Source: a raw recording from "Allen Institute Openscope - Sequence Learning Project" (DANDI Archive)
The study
Head-fixed mice on a running wheel passively watch three 2 s natural movie clips (A, B, C) while two-photon microscopy images four visual cortical areas at two depths each. Random-order sessions come before and after training on the fixed sequence A-B-C. The study asks whether cortical neurons come to predict a learned sequence, and whether this is common to several areas.

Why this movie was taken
It is one excerpt of many, not chosen for its content, from a random-order session with no earlier training on record. Awake female mouse 687158, 126 days old, Cux2-CreERT2;Camk2a-tTA;Ai93: GCaMP6f in upper-layer excitatory neurons brightens when a cell fires. Anteromedial visual cortex (AM), 260 µm deep, 31 min into the session. Left: fluorescence, fixed contrast. Right: dF/F against each pixel's median in this clip, 0% (black) to +59% (white); flickering speckle is noise. 142 frames over 59.32 s, about 0.42 s apart, each averaging 4 raw frames; 1.21 µm per pixel; motion-corrected by the authors, smoothed; bleaching not corrected. Onsets (s): A 4.8, 6.8, 12.8, 24.8, 28.8, 30.8, 38.8, 42.9, 56.9; B 2.8, 8.8, 16.8, 18.8, 36.8, 44.9; C -1.2, 0.8, 10.8, 20.8, 22.8, 32.8, 40.9, 46.9, 48.9, 52.9, 54.9; grey 14.8, 26.8, 34.8, 50.9, 58.9. Running: 3 s means 8-44 cm/s, lowest around 18-21, 36-39 and 51-54 s.

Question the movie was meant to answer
Which cells, if any, change in brightness, when, and does this relate to the clips, the grey screen or running?

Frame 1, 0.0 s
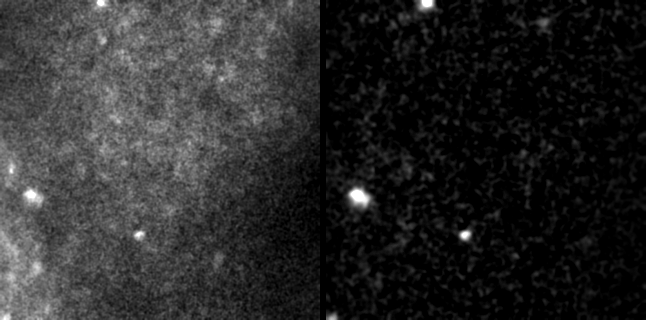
The neurons here are excitatory cells in the upper layers of AM, a higher visual area that receives input from primary visual cortex and other regions and also carries signals related to running and internal state. When such a cell fires, calcium enters through voltage-gated channels and binds GCaMP6f, which brightens quickly and then fades over several hundred milliseconds, so brightness follows recent spiking rather than single spikes. Upper-layer firing is known to be sparse, with most cells silent at any moment. The experiment will ask whether particular cells follow clips A, B or C, the grey screen or running. With no earlier training on record and a random order, this should be a baseline before any prediction of the sequence is learned.

At 1.2 s into a C clip, only a few sites are active. A large, slightly elongated source near one side, probably a soma or two touching ones, a smaller compact one deeper in the field, and two cut off by the field edges stand well above their own median for this minute. The remaining tissue shows dim, diffuse fluorescence, probably neuropil and resting cells. Because firing began before the movie, this frame alone cannot tie these cells to clip C.

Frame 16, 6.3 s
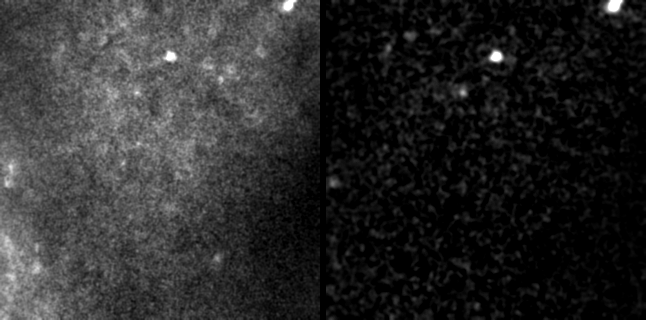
Activity passes from one small set of neurons to another as the clips change, but two cells repeat across the first pair of Cs. The compact cell and the one at the upper field edge are bright 1.2 s into the first C and again about a second into the second. The edge cell dims between them and is back at 2.1 s. The compact cell never goes dark, yet it loses about a third of its signal by 0.4 s and climbs to a new maximum at 1.7 s, 0.9 s into C, so fresh calcium entered and both cells probably fired again. Both have faded by 3.4 s, in B. The large source does not repeat: it is nearly gone by 2.1 s, so firing at a fixed point in C explains it poorly.

During B, a cell beside the bright tissue patch lights up at 3.4 and 4.2 s, then falls close to baseline by 5.0 s, as expected if spiking stops and GCaMP6f releases calcium. Late in A, at 6.3 s, two previously quiet cells fire strongly, one cut by the field edge, and a third rises weakly beside them.

Different inputs from each clip could drive this turnover, but sparse spontaneous or running-related firing could too. The A starting at 6.8 s gives the first repeat test for the newest cells.

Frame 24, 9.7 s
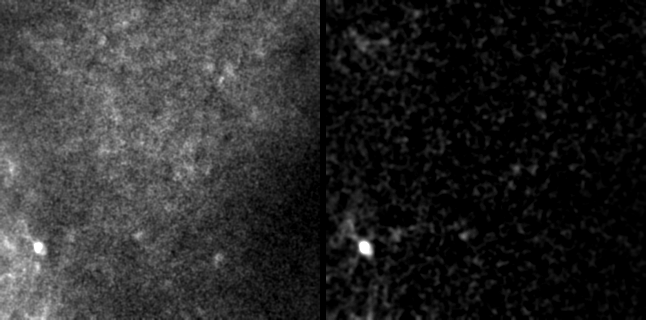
The newest pair fails its first repeat test. Both cells fired 1.5 s into the last A, but neither is bright at the matching point in this A (8.0-8.4 s). A fixed, reliable response to that part of A is therefore unlikely, though cortical responses often skip trials. Both had already dropped sharply by 6.7 s, a decay fast enough for a brief burst that has ended.

Different neurons take over. By 7.6 s, 0.8 s into A, one cell near the bright patch and another high in the field are lit. The upper one is nearly gone by 8.0 s, while the lower fades through 8.4 s to a faint trace at 9.3 s, probably after a stronger or longer burst. Two small sources appear at 9.3 s, 0.5 s into B. One of them is the compact cell that was bright in both earlier Cs, so its firing is not confined to C. Both mostly fade as a cell on the patch edge fires at 9.7 s, 0.9 s into B. It sits where a cell fired 0.6 s into the first B, which makes it a repeat candidate. Brief, scattered firing still explains most of this turnover.

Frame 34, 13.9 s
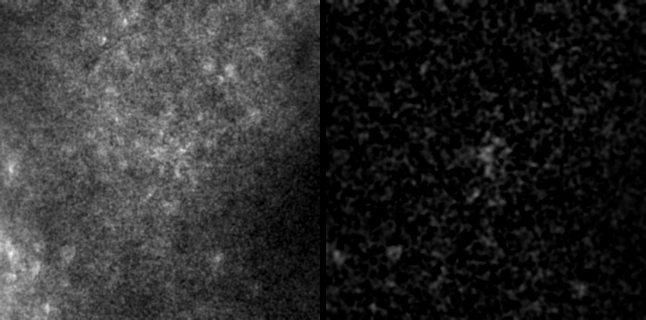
The compact cell returns in C, while the patch-edge neuron fires in bouts that straddle a clip change. The compact cell is dark through 11.4 s, then bright at 11.8 s, 1.0 s into C. It was also bright 1.2 s into the first C and peaked 0.9 s into the second, so despite its burst in B it is now the best candidate for a C response. The upper-edge cell does not recur, which weakens its own link to C.

The patch-edge cell fades from 9.7 s, late in B, through 10.9 s, then brightens again by 11.4 s, 0.6 s into C. Decaying GCaMP6f cannot regain brightness without new calcium entry, so the cell probably spiked again. This weakens its standing as a B-specific candidate; a broadly driven or spontaneously bursting cell fits as well.

A third neuron, higher in the field and already faintly lit at 10.9 s, joins at 11.8 s. It and the compact cell drop sharply by 12.6 s, while a cell near the lower edge, lit since 12.2 s, stays bright late in C. By 13.9 s, 1.1 s into A, no soma is strongly active. A faint, diffuse mid-field rise remains, perhaps neuropil or slight tissue movement in depth.

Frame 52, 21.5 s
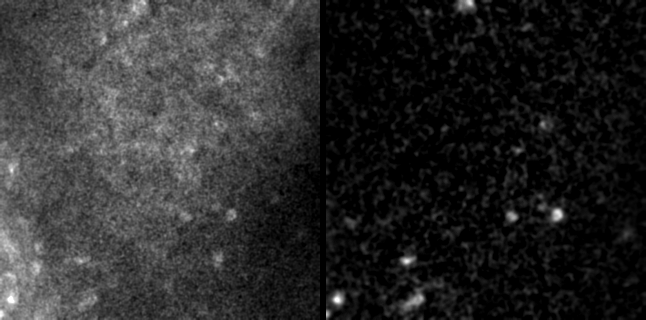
AM neurons keep firing after the clip is replaced by a grey screen, so these bursts do not need an ongoing movie. A cell near the patch and the upper-edge cell of the first two Cs are bright at 15.1 s, 0.3 s into grey, but the edge cell had risen by 14.3 s and the other by 14.7 s, so both began in A and the grey cannot have started them. By 16.4 s both have dimmed, while two other somata and an elongated process, probably a dendrite, light up, which could be a delayed offset response or spontaneous firing.

By 17.7 s, 0.9 s into B, the population is nearly quiet. A side-edge cell is then bright from 18.1 to 18.9 s, across the change from one B to the next, while a weak cell recurs across grey and both Bs.

By 21.5 s, 0.7 s into C, several cells in the lower field are active together. A patch cell and a different upper-edge cell were already lit at 20.2 s, and three others were faintly raised then, so recruitment probably began before C. All of this falls within slow running (13-17 cm/s from 18 s, down from about 40), so a change in drive or a slight focus shift remains possible.

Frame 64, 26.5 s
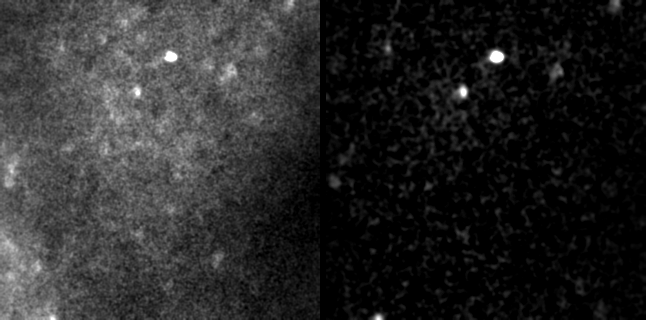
AM moves from a loose group of active cells into near silence, then into a few strong bursts, and the back-to-back C clips do not reproduce the same group. A mid-field cell, barely raised at 21.5 s, is brightest at 21.9 s. By 22.3 s one lower-field neuron is still bright while its brighter neighbour has faded sharply, so members did not stop together. None of these is prominent at 24.0 s, 1.2 s into the second C, when a cell near the patch flares. A side-edge cell bright at 23.1 s was already lit at 22.7 s, just before that C began, so the onset cannot explain its start. The compact cell of earlier Cs stays dark at 21.9 s and is only weakly raised at 24.0 s, so its C response can fail. Both trials fall in slow running, which might have reduced the response.

At 24.8 s, as A begins, almost no soma is active. By 26.5 s, 1.7 s into A, two upper-field cells and one cut by the lower edge fire strongly. The first upper cell was bright by 26.1 s; the second rose within the next frame. The same two were lit 1.5 s into the A at 4.8 s, strongly and weakly, so this is a partial repeat of a late-A response, though they were absent in the A at 6.8 s. Running is not at a listed low here.

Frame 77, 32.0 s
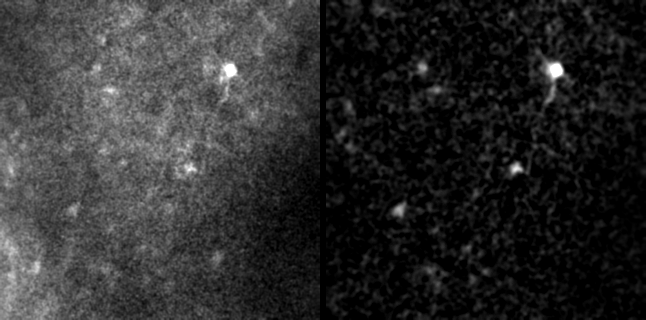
AM continues to hand activity from cell to cell, and back-to-back presentations of A do not recruit the same neurons. At 27.3 s, 0.5 s into grey, one upper cell has dimmed sharply while its partner remains bright; a mid-field cell has newly fired, and so has the upper-edge cell that was lit around the previous grey onset. None of the upper pair is bright at 30.3 s, 1.5 s into the next A, which weakens the late-A response. Instead a central cell, barely raised at 29.4 s, peaks there and is fading by 31.1 s. It is dark at 32.0 s, 1.2 s into the second A.

One neuron on the upper side does repeat, but across conditions. It is faint late in the earlier A, bright at 26.9 s, only 0.1 s into grey, brightest at 27.8 s, back near baseline by 29.0 s, then strongly lit at 32.0 s. Attached processes brighten with it both times, probably dendrites whose calcium rises with backpropagating spikes; at 28.2 s the main one has faded while the soma stays bright. Firing in both grey and A argues against clip specificity. Speckle also rises, so a slight focus shift may contribute. No listed running low falls here.

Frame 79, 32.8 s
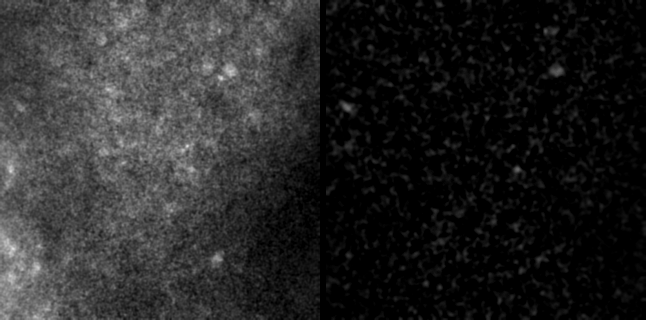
AM falls from scattered firing to near silence before clip A ends, so the arrival of C at 32.8 s cannot have caused the quieting. The upper neuron has lost most of its signal by 32.4 s, 1.6 s into A, and is only faintly raised at 32.8 s, as expected if its burst ended and GCaMP6f released calcium. Its process disappears by 32.4 s while the soma is still lit. Thin dendrites are known to clear calcium faster than somata, but the speckle falls too, so a brief focus shift may have contributed.

The other active cells do not share one time course. The mid-field cell and one near the patch fade steadily, while an upper-left cell brightens at 32.4 s and is gone one frame later, probably after a very brief burst. A weak cell near the side edge persists into the start of C. Staggered endings favour separate short bursts over shared shutdown.

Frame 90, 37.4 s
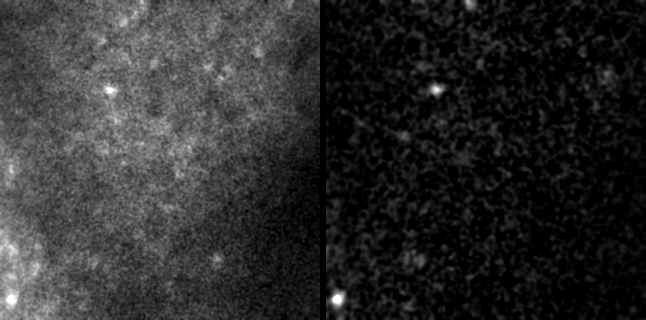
AM goes from near silence to firing that starts late in C, and the compact cell again answers C. At 33.7 s, 0.9 s into C, no soma stands out. By 34.1 s, 1.3 s into C, the compact cell and a lower-edge cell burst from darkness; the same two fired 1.0 and 1.4 s into the C at 10.8 s. Grey comes later and cannot have started them. The compact cell has now been bright about a second into four of six Cs, weak in one and silent in one, the last two during slow running. It also brightens again at 35.3-35.8 s, in grey.

At 35.3 s, 0.5 s into grey, the upper-edge cell is very bright, having been dark at 34.9 s. It has now been lit in all three greys, but it led the first and also fired in the first two Cs, so it is not grey-specific. A mid-field source sits in a diffuse haze, probably dendrites or neuropil, already present at 34.9 s. Most of this fades by 36.6 s, while a small source is lit.

At 37.4 s, 0.6 s into B, a compact upper-field cell and a patch cell are strongly active. The patch cell and a second upper-edge source, weaker now, also fired together at 20.2-21.5 s. Running is slow both times, so slowing may recruit them, or may shift the focal depth slightly.

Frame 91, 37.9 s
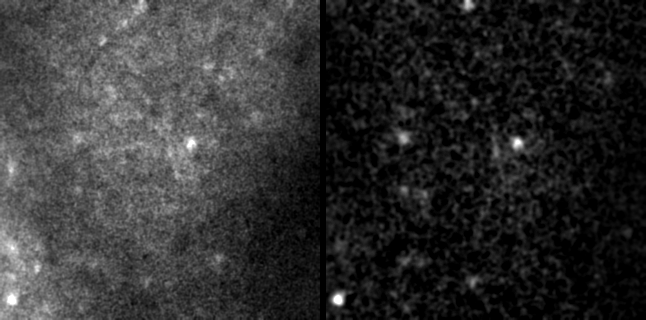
AM hands activity between neurons within a single clip: 1.1 s into B, the compact upper-field cell has dropped to near background while a central cell, dark one frame earlier, is strongly lit. GCaMP6f is known to lose most of a brief signal in about 0.4 s, so the first cell probably fired a short burst and stopped, and the second began spiking within this interval. A third neuron, toward the side edge, was faintly raised at 37.4 s and is now clearly brighter, so its calcium was probably already climbing.

The patch cell stays bright, which suggests continued or repeated spiking, and the upper-edge source also persists. The whole field brightens to its highest level so far, so neuropil activity or a small focus shift probably accompanies slow running here. Neither easily explains one soma vanishing as another appears. Different moments of B could recruit different cells, but one trial during slow running cannot separate that from a slowing-related group or sparse spontaneous bursts. The B at 44.9 s offers a repeat test, near 46.0 s.

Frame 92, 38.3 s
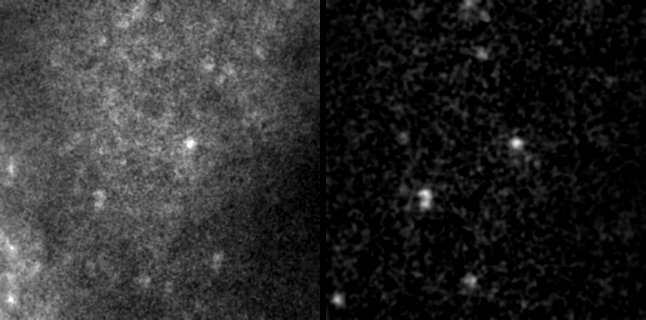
AM keeps turning over its active neurons within B. By 38.3 s, 1.5 s into the clip, a two-lobed source below the side-edge cell has risen from a faint trace to strong brightness in one frame, so calcium probably entered during a fresh burst. The lobes could be two touching cells or one soma whose nucleus excludes GCaMP6f. An upper-field cell and one near the lower edge rise more weakly.

The earlier cells do not share one ending: the side-edge cell has lost most of its signal and the patch and upper-edge sources have dimmed, yet the central cell remains nearly as bright. Because the side-edge cell's calcium fell in the same 0.4 s, the central cell probably kept spiking.

This recruitment precedes A at 38.8 s, so A cannot have triggered it. It might mark a late moment of B, slow running or chance; the matching point in the next B is near 46.4 s.

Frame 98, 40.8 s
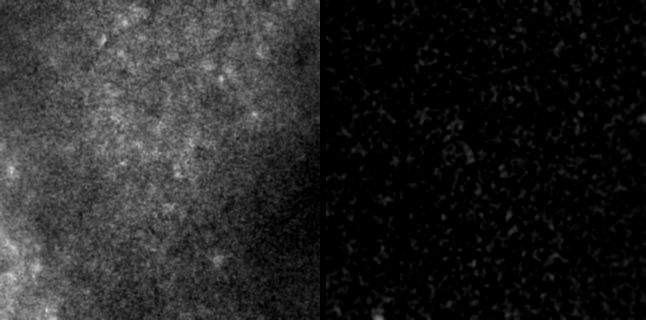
AM exchanges its late-B group for a smaller set, then goes nearly silent before C begins. The central cell loses most of its signal by 38.7 s, and the two-lobed source, still bright then, is gone by 39.1 s, so its burst had probably ended. A cell higher on the side edge is already rising at 38.7 s, about when A starts at 38.8 s, so A is an unlikely trigger. It peaks around 39.1-39.5 s and is faint by 40.4 s.

During A, an upper-field source is bright at 39.1 s beside a thin, beaded process, perhaps a dendrite, and is nearly gone by 40.0 s. A cell below the centre lights at 39.5 s and then weakens. At 40.4 s, 1.6 s into A, the upper-field cell that fired strongly late in the As at 4.8 and 24.8 s is faintly raised, at most a weak repeat. A diffuse mid-field haze appears in the same frame, probably neuropil or a brief focus shift. By 40.8 s only two weak sources at the field edges remain. These staggered, short episodes still favour sparse bursting over one response locked to A.

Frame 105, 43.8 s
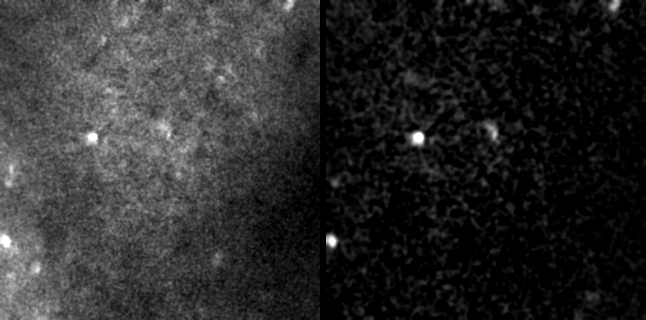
AM stays almost silent through this C, then fires strongly within the first second of A. At 42.1 s, 1.2 s into C, only one upper-field cell stands out, at the place of a cell lit 1.0 s into the C at 10.8 s; it is nearly gone by 42.5 s, probably after a brief burst. The compact lower-field cell stays dark throughout, its first failure outside slow running, so its C response is frequent but not certain: bright in four of seven Cs so far.

As A begins at 42.9 s, a source near the patch and a thin process, perhaps a dendrite, are faintly raised, too early to credit to A. A separate side-edge cell is bright by 43.3 s and stays lit at 43.8 s. By then another compact neuron, toward the side edge and dark one frame earlier, is intensely active, an upper-edge cell has joined it, and a faint mid-field streak has become a crescent.

These rises could be an early-A response, but no soma was strongly active 1.1 s into the A at 12.8 s. Diffuse signal rises too, probably neuropil activity or slight focus movement.

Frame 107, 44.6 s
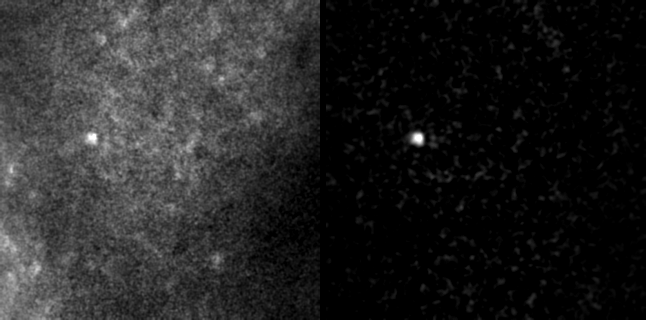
AM narrows to a single strongly active neuron before A ends. The compact cell, which fired within the first second of A, is still intense at 44.2 and 44.6 s, while the side-edge cell falls to a faint trace by 44.2 s and is then gone. The upper-edge cell and the mid-field crescent vanish within one frame. The compact cell therefore probably kept spiking, or fired a much larger burst; its signal exceeds the display range, so some early decay could be hidden.

The diffuse signal fell together with the crescent, so brief neuropil activity or a small focus shift may explain both, but neither easily accounts for one soma staying bright. At 1.7 s into A, the upper-field pair seen at this point in the A at 24.8 s is absent, further weakening a reliable late-A response. Because the compact cell is lit before B starts at 44.9 s, its residual calcium must not be counted as a B response.

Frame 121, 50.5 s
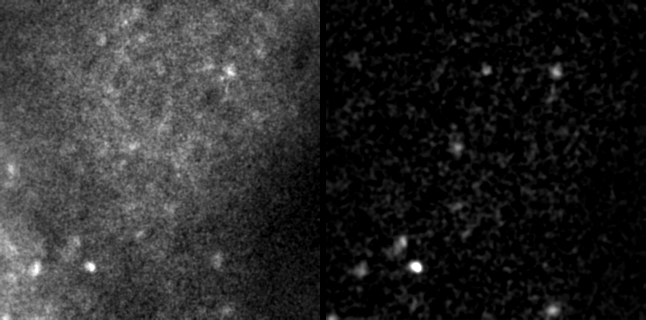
AM falls nearly silent through B, then one neuron gives the clearest clip-related firing yet. The cell that was intense in A has lost most of its calcium by 45.4 s, and at 46.7 s, 1.8 s into B, no soma stands out. The two-lobed source is absent, so its response in the previous B was not reliable.

The compact lower-field cell, almost dark at 47.1 s, bursts nearly alone at 48.0 s, 1.1 s into C, fades by 48.4 s, then climbs again to 50.1 s, 1.2 s into the second C. That second rise needs new calcium entry. It has now been bright 0.9-1.3 s into six of nine Cs, at a delay too long for a simple onset response, so it probably follows something about a second into C, either an image feature or motion in the clip. It has not done so in any A or grey at that point, except as residual firing after C.

Around it, two patch cells and one beside them light at 48.4 s, with a weaker lower-edge source. The cell beside the patch, one patch cell and the lower-edge source are raised again at 50.5 s. They may form a looser late-C group, though two adjacent trials cannot exclude chance. Running is fast in both Cs, and these rises precede grey and the listed slowing.

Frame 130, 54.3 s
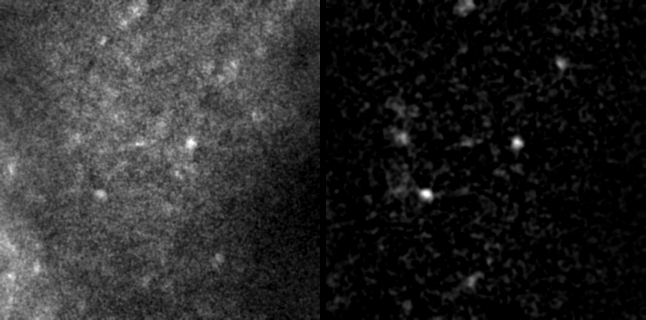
AM now re-forms part of an earlier group as running slows, and C fails to drive its best candidate. At 54.3 s, 1.4 s into C, the compact lower-field cell and the cell beside the patch are both dark. The latter had lost most of its calcium by 51.3 s, so its late firing in the two previous Cs was not reliable. The compact cell's earlier silent and weak Cs, at 20.8 and 22.8 s, also fell in slow running, though it missed one at ordinary speed too.

The cells that do fire are familiar. The two strong somata at 54.3 s, dark at 53.4 s, sit where the central cell and one lobe of the two-lobed source fired at 37.9-38.3 s in B. The upper-edge cell lit at 53.4-53.9 s is the one seen at 20-22 and 37-38 s, not the one from the first two Cs. The clips differed (B, C and grey), but running was slow, or had just been slow, each time. In AM many cells are known to be less active at higher speed [PMC8967903], though a small depth shift when the mouse slows could also expose them.

Grey brings no shared burst. AM is nearly silent at 51.7 s, and no upper-edge cell is bright, unlike in the earlier greys. At 52.2 s one compact neuron, weakly active at 16-21 s, fires strongly beside weaker ones; it has faded by 53.0 s.

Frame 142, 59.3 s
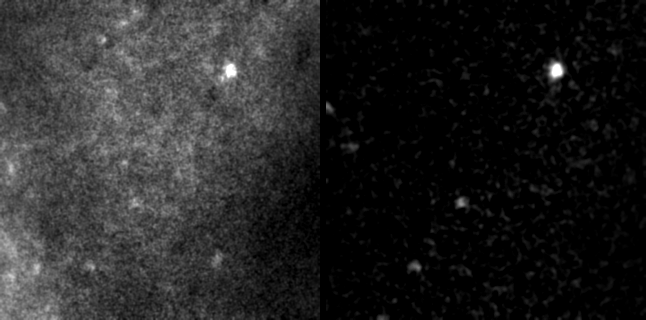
AM ends the minute with short bursts passing between neurons, and with one of them again locked to C. At 56.0 s, 1.1 s into C, the compact lower-field cell fires almost alone, near its strongest of the minute. It has now been bright 0.9-1.3 s into seven of eleven Cs, weak in one and silent in three. At that point in the nine As and six Bs it never rose this way. The cell beside the patch stays dark at 56.0 and 56.8 s, so it does not share this tuning. Two cells bright at 55.1 s, only 0.2 s into that C, probably began firing at or before its onset. One is the upper cell that fired late in two As, so its firing is not confined to A.

In A, an upper-field neuron is intense at 57.6 s, 0.7 s after onset, with a process below it that is probably a dendrite. It sits where the cell lit in grey and A at 27-32 s did. Its calcium falls by 58.5 s and has climbed again by 58.9 s, as grey begins, so it spiked anew too early for an offset response. At 59.3 s the process has faded while the soma stays bright, as expected if thin dendrites clear calcium sooner. Bursting across conditions argues against A specificity.

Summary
AM's upper-layer excitatory neurons fire sparsely in short bursts. Spikes admit calcium, GCaMP6f brightens, and the signal usually fades within about a second. Over this minute, activity mostly passed between small, changing groups, with near silence between them (13.9, 24.8, 33.7 and 46.7 s). One compact lower-field cell stood apart: it was bright 0.9-1.3 s into seven of eleven Cs (0.0, 1.7, 11.8, 34.1, 48.0, 50.1 and 56.0 s). A second pattern followed running. A patch cell, an upper-edge cell and several mid-field cells fired in or just after slow running (20-22, 37-38 and 53-54 s), under different clips. In A, one neuron stayed intense from 43.8 to 44.6 s while its neighbours faded. An upper-field cell burst around 27-28 s in grey, at 32.0 s in A and from 57.2 s in A into grey. Many other starts and endings were staggered, as independent bursting would give.

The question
Partly answered. Many cells brighten, and one probably relates to clip C. It was weak in one C (24.0 s) and silent in three (21.9, 42.1, 54.3 s). It fired strongly outside C once in B (9.3 s) and again in the grey after C (35.3-35.8 s). Shuffling the clip labels rarely gives so strong a link (about 2% of shuffles, counting every source and condition), so tuning is likely but needs more trials. Other candidates failed: the cell beside the patch (48.4, 50.5 s) stayed dark in the next two Cs; an upper cell fired strongly late in two As (6.3, 26.5 s) but also in C (55.1 s); B's two-lobed source did not return in the next B. Grey did not silence AM. One upper-edge cell was lit in three greys (15.1, 27.3, 35.3 s), but it led the first, missed the fourth (51.3 s) and fired in C. Eighteen of 76 sources were clearly brighter at lower speed, against about five expected by chance alignment. A small, repeatable change in the resting tissue during slowing means a depth shift may contribute. Identities were matched by position.

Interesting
1. The compact cell's silent or weak Cs at 20.8, 22.8 and 52.9 s fell in slow running, and it responded in seven of the other eight. Running might raise the reliability of its response, as reported across mouse visual areas for running against stationary [PMC8967903]. Confidence is low, with three slow trials. All C trials of the session sorted by speed would test this.

2. A group fires when the mouse slows (20-22, 37-38, 53-54 s). In AM, activity often falls as speed rises [PMC8967903], so slowing may release these cells. Confidence is moderate for the link, low for the cause. Imaging neighbouring depths with a calcium-insensitive red marker would separate firing from a focus shift.

3. One upper neuron's dendrite-like process lost most of its signal within a frame while the soma stayed lit, in three bouts (27.8-28.2, 32.0-32.4 and 58.9-59.3 s). It is probably a dendrite clearing calcium faster because it is thin. Confidence is moderate; faster volumetric imaging would test it.

